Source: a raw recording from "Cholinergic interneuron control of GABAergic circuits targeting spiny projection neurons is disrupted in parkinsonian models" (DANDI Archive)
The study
The authors ask how striatal cholinergic interneurons act, through acetylcholine, on GABAergic interneurons that regulate spiny projection neurons, and compare this circuit in control mice and mouse models of Parkinson's disease.

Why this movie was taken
It is one of many repeated trials imaging electrically evoked acetylcholine release in fields from both groups; it was not picked for what it shows. This is a 280 µm sagittal striatal slice from a Parkinson's-model mouse (male C57BL/6; keyword dopamine depletion; mouse 2, slice 2, field 1, trial 1). GRAB-ACh3.0, a membrane sensor that brightens on binding extracellular acetylcholine, is imaged by two-photon at about 51 ms per frame, 0-11.61 s. One electrical pulse is logged at 4.95 s, from an electrode outside the field. Left: fluorescence, fixed linear contrast. Right: dF/F against the 3 s before the pulse, -20% (black) to +150% (white), more heavily smoothed, dim pixels damped. The field is a 50 µm disc (0.13 µm raw pixels, enlarged 3x); black corners and central dot are unscanned. Frames are smoothed over three in time, blurring exact onset; fine flicker is photon noise; motion and bleaching are uncorrected. No structures are labelled. Any drug treatment is listed in a trials table not given here.

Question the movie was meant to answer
Does the acetylcholine sensor signal change around the electrical pulse in this field and, if so, when, where, by how much and for how long?

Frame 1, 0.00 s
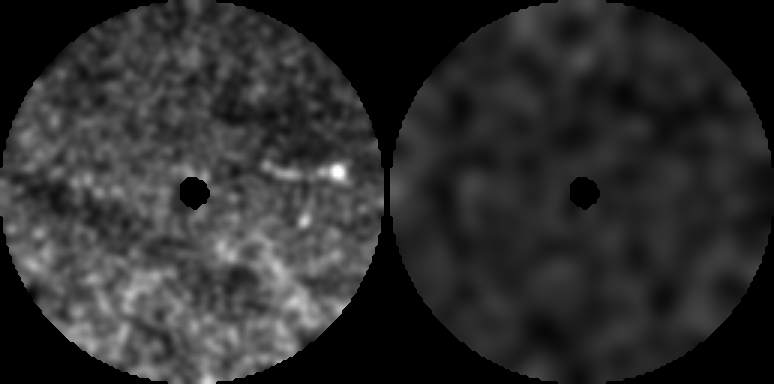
This field is a patch of striatal neuropil in which cholinergic interneurons, a few percent of striatal neurons, spread very dense, varicose axons among spiny projection neurons and GABAergic interneurons. In other slice work these cells often fire spontaneously, and cholinesterase quickly clears the acetylcholine they release. Released transmitter excites some GABAergic interneurons through nicotinic receptors, which can in turn inhibit projection neurons; muscarinic receptors act more slowly and also restrain further release. Dopamine normally curbs cholinergic cells through D2 receptors, so its loss in this model may alter release. The pulse at 4.95 s will probably recruit cholinergic axons directly, and other inputs too, testing how much acetylcholine reaches the sensor and how long it stays.

For now the tissue is unstimulated. GRAB-ACh3.0 lights a fine, continuous mesh of membranes, with a thin, bright process ending in a swelling that is probably a strongly expressing neurite; its brightness may reflect sensor amount rather than local acetylcholine. Darker patches could be somata, fibre bundles or weakly expressing tissue. The dF/F map stays near zero, with only patchy, noise-like variation, so no release event stands out; because the map is relative, steady acetylcholine tone could still be present.

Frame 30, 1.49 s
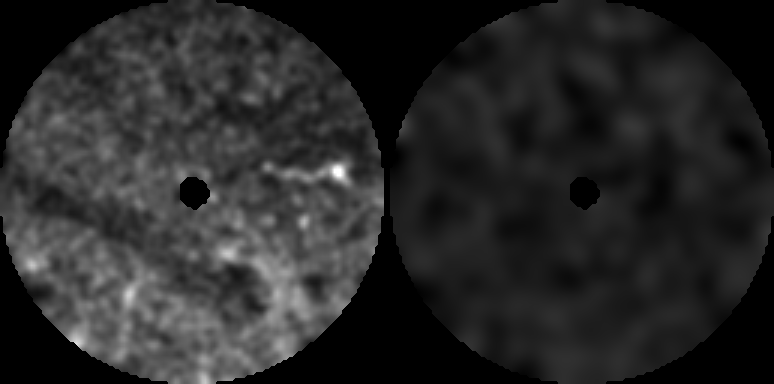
The neuropil stays at its resting acetylcholine level, with no release event that stands out from the noise over this first 1.5 s. Small lighter and darker patches in the dF/F map appear in new places from one moment to the next. None grows, spreads or fades as a local puff of transmitter would. The GRAB-ACh3.0 signal as a whole falls by about 4%, fastest at the start. Other fields of this study, control mice included, also start a few percent above their pre-pulse baseline, so early bleaching explains this better than a fall in ambient acetylcholine.

The bright neurite and its swelling hold their shape and position, as do the dark band and the dark patches, so the tissue is stable enough to compare before and after the pulse. Cholinergic interneurons may still be firing: asynchronous release from many varicosities, cleared quickly by cholinesterase, could give a steady tone that this relative measure would hide.

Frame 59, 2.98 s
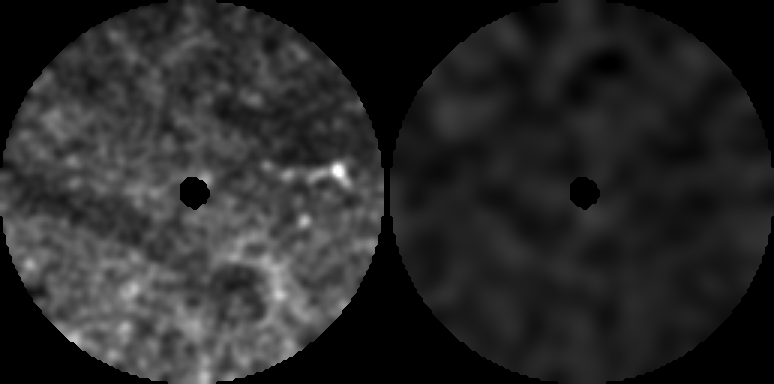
The neuropil is still at rest, with no acetylcholine release that stands out in this 1.5 s. The faint patches in the dF/F map, including the darker spot in this frame, do not persist or spread, so they fit photon noise better than transmitter puffs. From about 1.95 s the tissue is inside the 3 s baseline window, so the map should average near zero. This flatness argues against large, synchronous spontaneous release but says nothing about steady tone. The slight darkening suggested earlier does not clearly continue.

One dark patch, roughly 8 µm across, repeatedly shows a brighter curved rim. GRAB-ACh3.0 sits in membranes, so this is probably a cell body, perhaps a spiny projection neuron, with its sensor-poor interior outlined by its own membrane or surrounding neuropil. A cross-cut vessel or fibre bundle is also possible.

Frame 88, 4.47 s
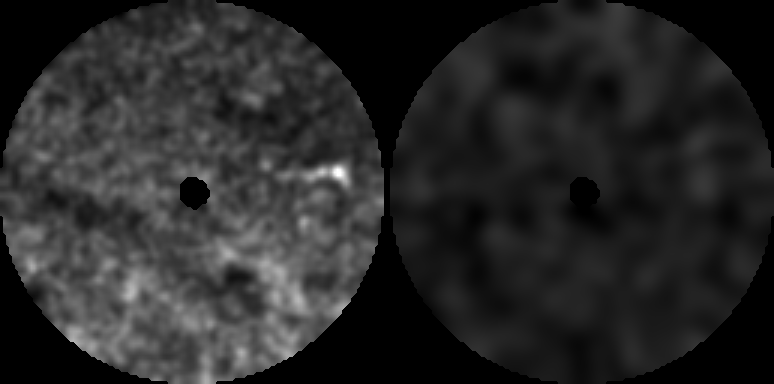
The neuropil stays at its resting acetylcholine level up to about half a second before the pulse, with no release event visible. Brief lighter patches in the dF/F map, such as one near the unscanned centre at 3.96 s, are gone by the next views. The darker spots in this frame are just as isolated, so photon noise explains both better than local release or clearance of transmitter.

The bright neurite, the oblique dark band and the probable cell body keep their places, although the cell body's rim comes and goes with the noise and its identity remains uncertain. With no obvious drift, a later rise seen across many structures would be hard to blame on movement. Cholinergic axons have had over four seconds without a visible synchronous discharge, so the pulse should meet terminals not recently depleted by a large burst, though ongoing tonic firing could still be holding release partly depressed, unseen here.

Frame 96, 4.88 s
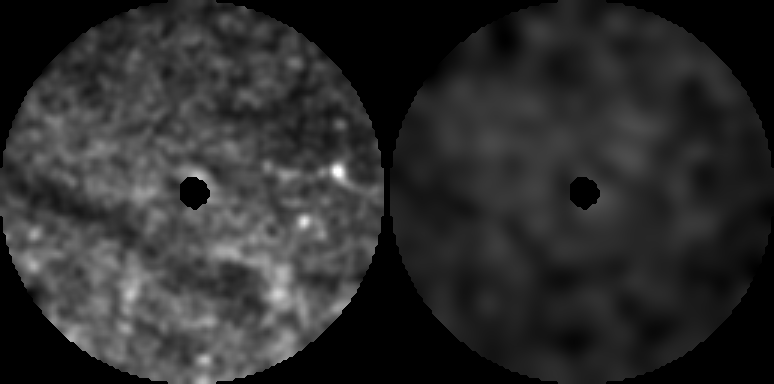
The neuropil stays at its resting acetylcholine level until about 4.83 s. A faint, broad GRAB-ACh3.0 rise, perhaps 10-20%, then appears at 4.88 s around the centre and in the tissue on one side of it. It spans many neurites, unlike the earlier isolated flecks. Although labelled before the pulse, this frame is averaged with the next one, which probably includes 4.95 s. The rise is therefore probably the first trace of evoked release blurred backward in time, although a spontaneous event or noise cannot yet be excluded.

The bright neurite changes outline slightly from about 4.6 s, but no more than photon noise made it do earlier, and the tissue does not shift. A small bright spot near it, visible since the start, brightens only at 4.88 s, along with the neuropil around it, so it may be a sensor-rich membrane meeting the same transmitter.

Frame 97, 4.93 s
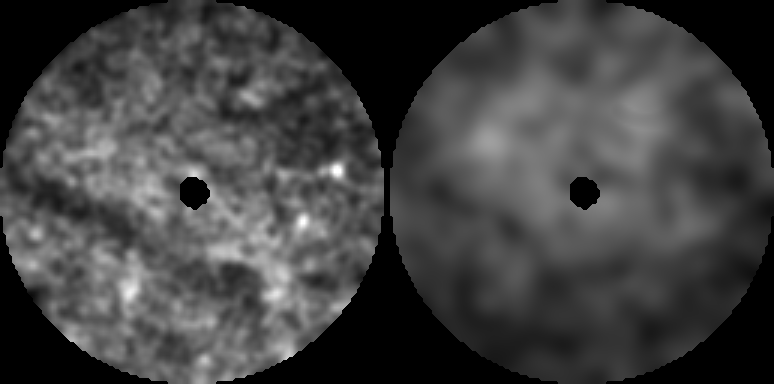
Cholinergic axons have now very probably released acetylcholine in response to the pulse. The GRAB-ACh3.0 rise grows in one frame from 10-20% to roughly 40-60% across the centre and the nearby part of one half of the neuropil, with a local peak near 80%. This speed and breadth suggest many varicosities firing together, with transmitter reaching membranes between them. The growth supports reading the 4.88 s rise as the pulse response blurred backward, since averaging again mixes in a later frame. It also makes noise a poor explanation for the overall rise.

The response is uneven: tissue beyond the probable cell body has risen only about 10%, the outer margin about 30%, and the bright neurite's swelling and the oblique dark band also lag. Fewer active release sites or less responsive sensor could explain this, as could scan timing, so the brightest patch is not yet a proven release hotspot.

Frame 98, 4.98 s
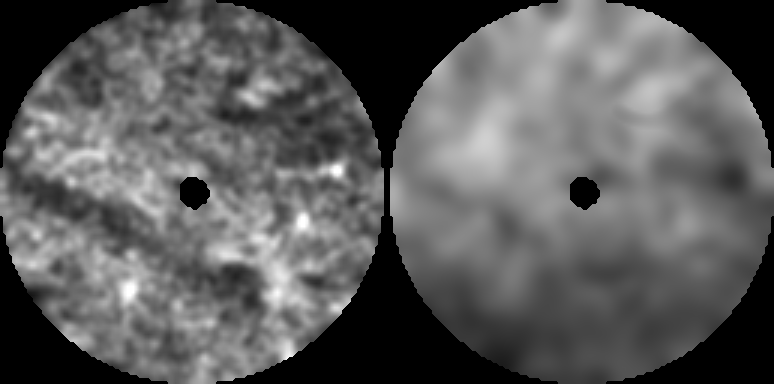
Acetylcholine released by the pulse now reaches sensor membranes across nearly the whole neuropil, and the GRAB-ACh3.0 signal is still climbing. In one frame the stronger half goes from roughly 30-60% to 70-90%. The earlier local peak rises in the same place to about 115%, so it is probably a real difference in release or sensor response, though still not a proven site. Part of this continued climb is probably sensor binding and frame averaging rather than further release.

The outer tissue has largely caught up with the centre. That need not mean transmitter spread outward: if the disc is scanned in a spiral, the centre and edge sample different moments around the pulse. Tissue beyond the probable cell body has risen to only about 20-40%, so timing alone looks less likely there; sparser release sites or weaker axon recruitment could explain it. The neurite's swelling barely responds, suggesting that its brightness reflects poorly responsive sensor or autofluorescence.

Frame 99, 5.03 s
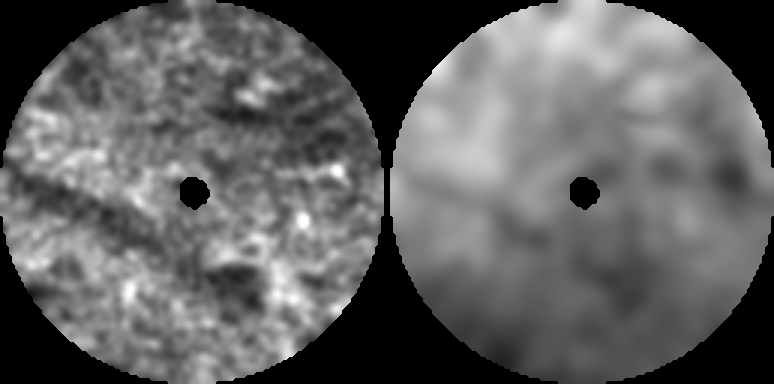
The neuropil response is at its peak, with acetylcholine release and clearance nearing balance in some places but not others. Around the centre the GRAB-ACh3.0 rise has already slipped from about 68% to 60%, and the early local peak holds near 110%. The outer tissue of the stronger half still climbs, to about 75-115% near its margin with patches approaching 130%. Transmitter spreading outward could do this, but other fields of this study, control mice included, show the same centre-before-edge order, so scan order, stretched by frame averaging, explains it better. Cholinesterase is probably already removing acetylcholine, while sensor unbinding may hide how fast.

The tissue beyond the probable cell body still climbs, from about 26% to 34%, but does not catch up, which strengthens the case for a real regional difference in release or sensor response. The neurite's swelling still barely responds. The oblique band rises about 50-60%, less than the roughly 80% of the neuropil beside it; a fibre bundle with few release sites or little sensor would do this.

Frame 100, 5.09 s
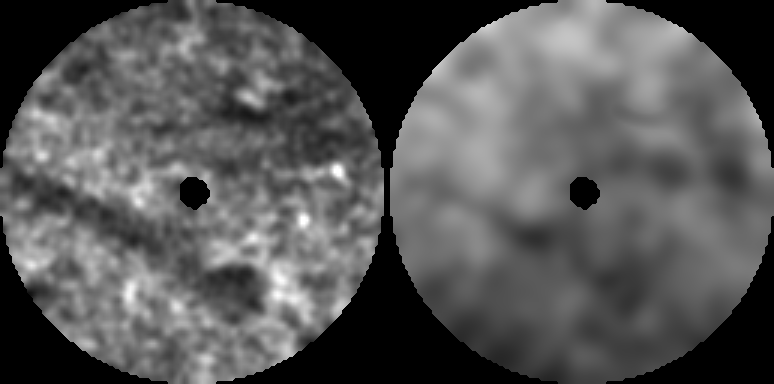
The neuropil has passed its peak about 0.1 s after the pulse, and acetylcholine clearance now probably outpaces release. In one frame the GRAB-ACh3.0 rise falls from about 60% to 47% around the centre and from about 85% to 73% in the stronger half. Its outer margin, still climbing last time, drops by the same sixth or so. A wave still spreading outward would have kept that margin rising, so the offset between centre and edge again fits scan timing better.

Cholinesterase and diffusion probably drive the fall, with sensor unbinding setting how quickly it shows. So early a drop points to brief release rather than prolonged discharge.

The fall is slightly patchy: a small area beside the oblique band holds near 75-80%, probably noise unless it persists. Tissue beyond the probable cell body also falls, from about 34% to 27%, roughly the same fraction as the stronger half. It peaked together with the rest and never caught up, so its weaker response is not merely a delay.

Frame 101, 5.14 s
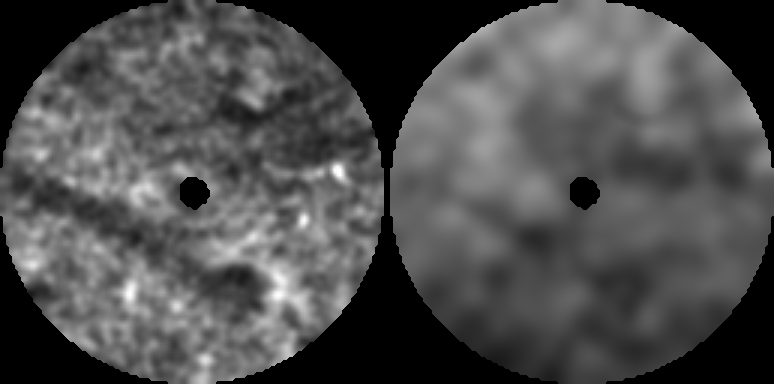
The neuropil keeps clearing acetylcholine, and the fall is now general. In the stronger half the GRAB-ACh3.0 rise drops in one frame from about 73% to 60%, and around the centre from about 47% to 38%. Losing signal this soon fits a brief, synchronous release followed by cholinesterase breakdown and diffusion, with no visible second discharge. Sensor unbinding probably slows the visible decline, so free acetylcholine may already be much lower.

The small area beside the oblique band remains near 70%, so it is less likely to be pure noise, although adjacent averaged frames share data. Slower local clearance, denser release sites or uneven sensor could explain it.

Tissue beyond the probable cell body falls too, from about 27% to 20%. Both regions are down to about two-thirds of their own peaks, so the weaker tissue appears to clear its smaller response at much the same proportional rate.

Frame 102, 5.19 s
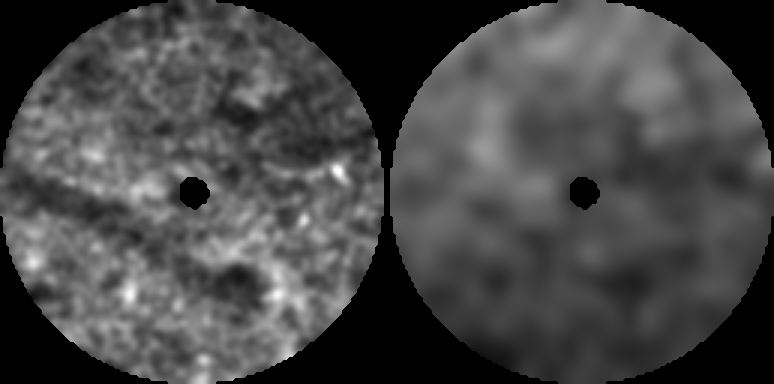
The neuropil is still clearing acetylcholine about a quarter of a second after the pulse, and the fall continues without a second release. Across the stronger half the GRAB-ACh3.0 rise drops from about 60% to 48%, and around the centre from about 38% to 33%. The tissue beyond the probable cell body slips from about 20% to 16%. Both regions are now at a little over half their peaks, so clearance is under way across the field rather than only where release was largest.

The pattern fades mostly in place. Stronger tissue dims without an obvious gain in neighbouring weak tissue, which fits local cholinesterase breakdown better than long-range spread, though short-range diffusion and sensor unbinding would look similar.

The small area beside the oblique band now slips to about 60%, so its holding was at most a brief delay. A patch farther into the stronger half stays near 75%; averaging and noise could explain this, so it does not yet show slower clearance.

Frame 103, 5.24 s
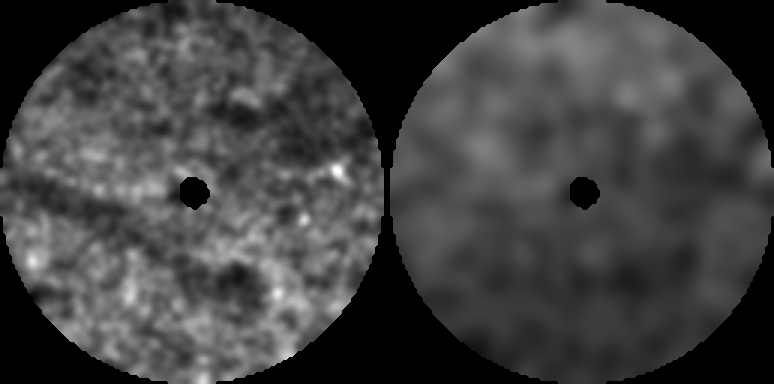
The neuropil keeps clearing acetylcholine, and by about 0.3 s after the pulse the GRAB-ACh3.0 rise in the stronger half is down to about 39%, from 48% one frame earlier. That is a little under half its peak, reached within roughly 0.2 s of it. Sensor unbinding and frame averaging probably stretch this time, so free acetylcholine may have fallen sooner through cholinesterase and diffusion.

The patches that stood out have all dimmed to about 45-60%, and one has broken into smaller spots. Their brief persistence therefore probably reflected noise and averaging rather than sites of slow clearance. As the response shrinks, photon noise shapes more of the fine pattern.

The coarse difference survives: tissue beyond the probable cell body is still weaker, near 14%, also a little under half its own peak. Both regions remain above baseline, so the sensor has not finished recovering, and no renewed release by cholinergic axons is visible.

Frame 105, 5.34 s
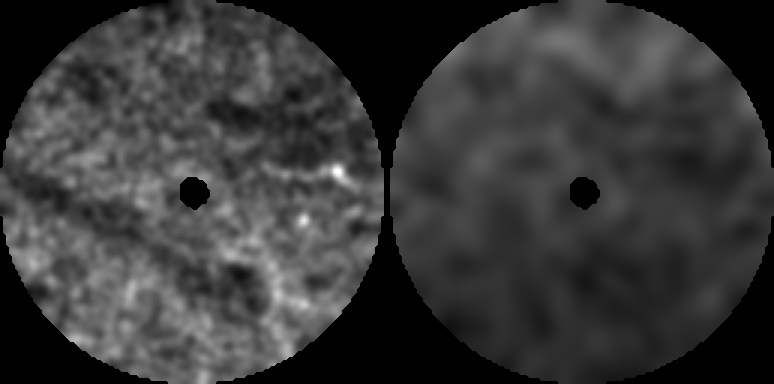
The neuropil is still clearing acetylcholine about 0.4 s after the pulse. The GRAB-ACh3.0 rise in the stronger half falls from about 39% to 24% over 0.1 s, with no second release. Its outer margin keeps about 32%, with a patch near 50% where the peak was among the highest, so a larger starting signal could explain much of this without slower cholinesterase breakdown.

Tissue beyond the probable cell body continues its decline, from about 14% to 7%. Its loss remains broadly proportional to that of the stronger half, so the regions probably differ more in release or sensor response than in clearance, although noise makes the smaller values uncertain.

The bright neurite's near segment and the cell body's curved rim stand out again, as expected when the surrounding neuropil dims. Nothing shows that the neurite itself has responded.

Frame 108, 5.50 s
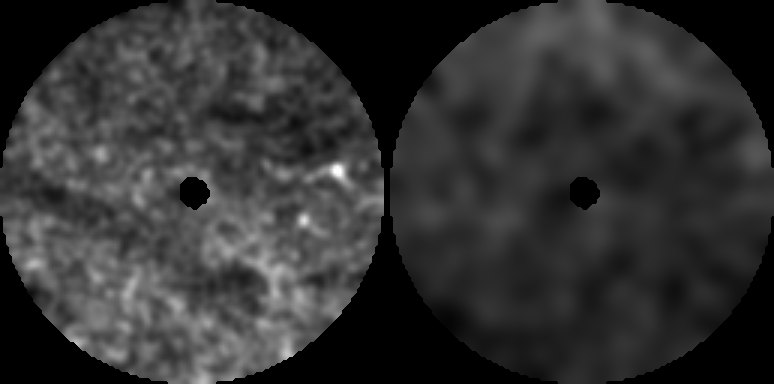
The neuropil is still clearing acetylcholine about 0.55 s after the pulse, but the fall is slowing. Averaged over the field, the GRAB-ACh3.0 rise slips over 0.16 s from about 18% to 11%; around the centre it halves from about 20% to 10%, and tissue beyond the probable cell body is within a few percent of baseline. A shrinking step is expected as cholinesterase and sensor unbinding act on what remains; no new release is visible.

The stronger half's outer margin keeps about 25%, with patches near 35%, and a strip reaching inward from it also persists. The margin still holds more than a quarter of its own peak, against about 15% for the tissue inside it, so a larger starting signal alone now explains it less well. Slower local clearance or lingering release are possible. The field's other margins have fallen as far as its interior, which argues against a general edge artefact.

The neurite and the cell body's outline flicker no more than they did before the pulse, so the tissue stays steady enough to trust the broad pattern, though not single small patches.

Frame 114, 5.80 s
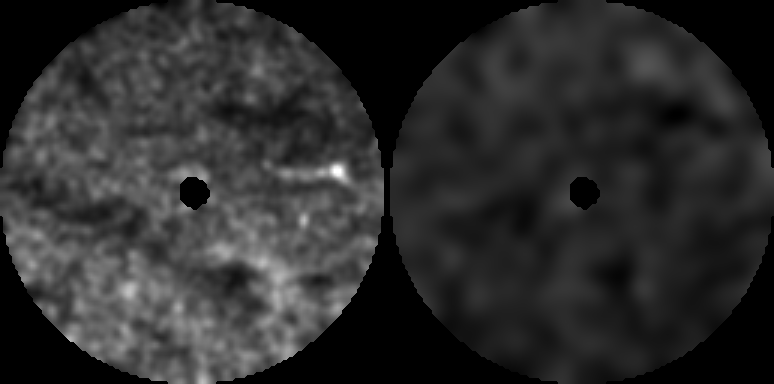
The neuropil has nearly finished clearing the evoked acetylcholine. By about 0.85 s after the pulse, the GRAB-ACh3.0 rise averages about 4% over the field, less than a tenth of its peak, and the coarse difference between the stronger half and the tissue beyond the probable cell body has almost vanished. Cholinesterase and sensor unbinding probably account for this tail; a small residue would be hidden by flicker or offset by bleaching.

The stronger half's outer margin declines more slowly, to about 20% at 5.60 s and 13% by 5.70 s. Any slower clearance or lingering release there was therefore brief, not a sustained local source.

A patch inside that margin brightens to more than 20% over the last two frames, next to one that darkens below baseline. Photon noise explains the pair better than renewed release by cholinergic axons, unless the patch persists.

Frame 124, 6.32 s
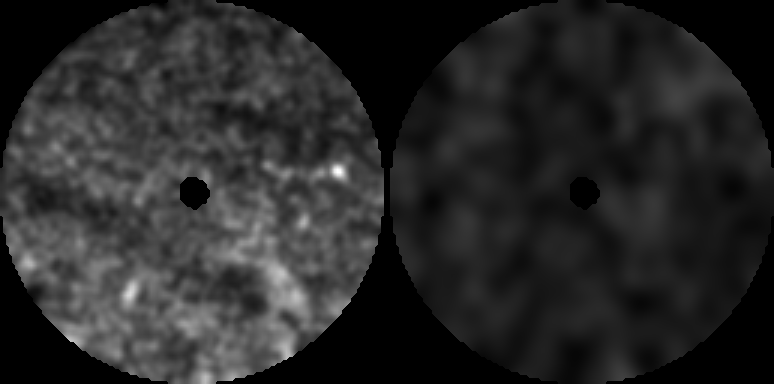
The neuropil has returned to about its resting acetylcholine level. By 6.32 s, roughly 1.4 s after the pulse, the GRAB-ACh3.0 signal over most of the field sits within about 10% of baseline, with no second release. Most of the response was gone by 0.85 s, so this interval shows only the last of the tail, a fall of about 5% in the field average.

The patch inside the stronger half's margin lasts until about 5.91 s, then fades into its surroundings by 6.06 s, so it was not a sustained release site. A faint 5-15% still comes and goes along that margin; brief residual acetylcholine or noise could each explain it.

The field average ends just below its pre-pulse value. Cholinergic interneurons can pause after stimulation in other work, which would lower ambient acetylcholine, but loss of the last residue plus bleaching is enough to explain so small a change. The neurite and the cell body's rim flicker only as they did before the pulse.

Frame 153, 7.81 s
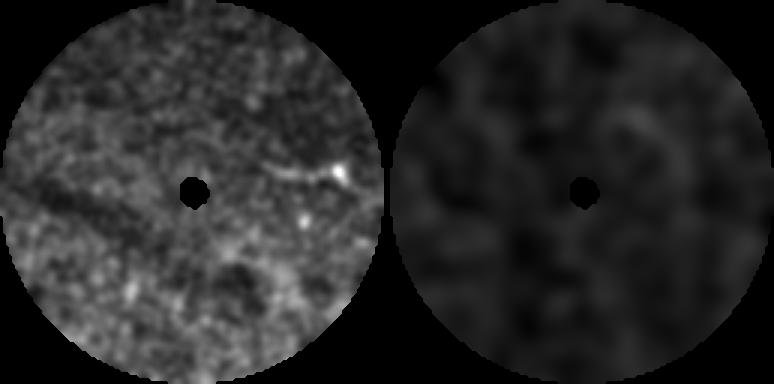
The neuropil stays at about its resting acetylcholine level from 1.4 to 2.9 s after the pulse, with no rebound or second release. The GRAB-ACh3.0 signal remains mostly within 10% of baseline, and the faint lighter patches, such as one near the margin at 6.83 s and a curved one beyond the centre at 7.81 s, do not persist from view to view. They match the flecks seen before the pulse, so photon noise is enough to explain them. The stronger half's margin no longer holds a steady excess, which argues against a lasting source there.

The field average drifts about 2% lower, continuing the slow decline seen before the pulse. Bleaching explains this without a sustained pause in cholinergic firing, though a small dip in tone would be hidden by it. Muscarinic restraint of the terminals could also outlast the transmitter, but without another pulse it cannot be seen; in other work dopamine depletion weakens that autoreceptor brake (PMC6587740).

The neurite and the spot beside it keep flickering as photon noise would make them, and the surrounding neuropil shows no matching rise.

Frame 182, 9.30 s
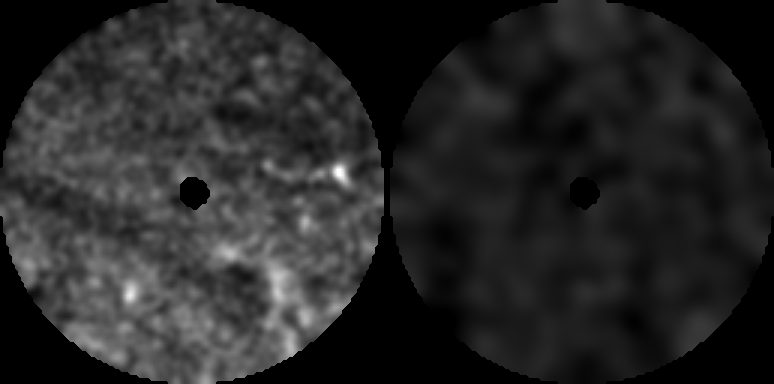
The neuropil stays at its resting acetylcholine level from 2.9 to 4.4 s after the pulse, with no delayed or spontaneous release that stands out. The GRAB-ACh3.0 signal remains mostly within about 10% of baseline. The curved patch seen at 7.81 s is largely gone by 8.07 s, and a lighter area at 8.53 s in the tissue above the neurite does not hold its shape, so photon noise is enough to explain both.

With quiet tissue on both sides of it, the single large transient is more securely tied to the pulse, although one trial cannot show how reliably the axons respond. Any rebound firing of cholinergic interneurons was too small or too asynchronous to see here. Lasting effects on GABAergic interneurons would also be invisible, because this sensor reports acetylcholine rather than their activity.

The spot beside the neurite fades, returns at 8.78 s and fades again while the swelling stays bright. So small a structure gives few photons, and noise alone makes it flicker this much.

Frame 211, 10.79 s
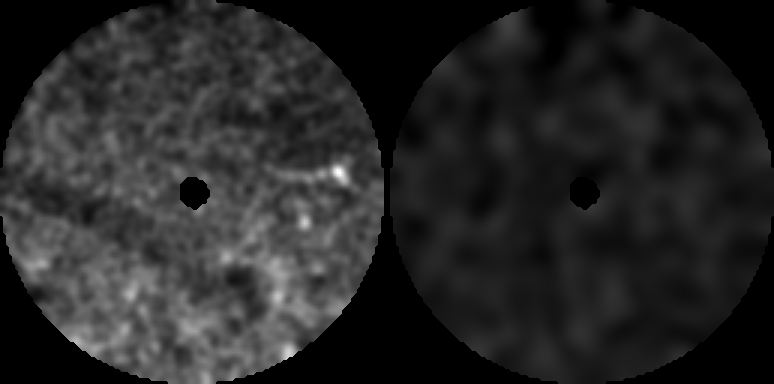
The neuropil stays at its resting acetylcholine level from 4.4 to 5.8 s after the pulse, with no late release by cholinergic axons that stands out. The GRAB-ACh3.0 signal remains mostly within about 10% of baseline. Small lighter patches, such as the streak between the centre and the margin at 10.27 s, lose their shape by the next view, as photon noise would. The map sits about 3-4% below zero. Other fields of this study, control mice included, end as low, so bleaching explains it better than reduced tonic firing.

The quiet period now lasts several times longer than the transient, so the single pulse left no lasting change in acetylcholine that this sensor can resolve. Whether the terminals have recovered their capacity to release is a separate question that only another pulse could test.

The probable cell body's rim blurs around 10.27–10.53 s while the neurite and its swelling remain, which fits photon noise rather than a cellular response.

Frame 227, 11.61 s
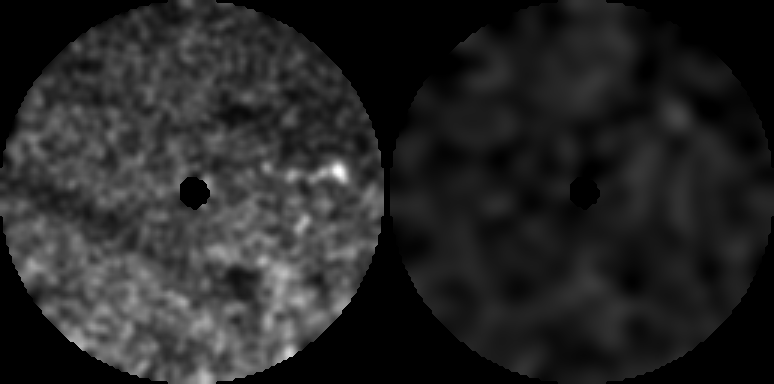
The neuropil ends the recording at its resting acetylcholine level, 6.7 s after the pulse, with no late release by cholinergic axons that stands out. The GRAB-ACh3.0 signal stays mostly within about 10% of baseline. A spot near 25% in the dim tissue above the neurite builds over only the last three frames, so it cannot be followed. Photon noise is enough to explain it: single spots this strong also occur elsewhere in the quiet period, and the last frame is noisier than those before it.

Over the whole trial, one pulse evoked one brief, field-wide release. It peaked within about 0.1 s, at roughly 60–110% in the stronger half, with patches near 130%, but 20–40% beyond the probable cell body. It halved by about 0.3 s and was nearly gone by 0.85 s. Synchronous release followed by cholinesterase breakdown and diffusion fits this best. Whether dopamine loss altered its size or duration, or how GABAergic interneurons responded, cannot be judged from this single trial.

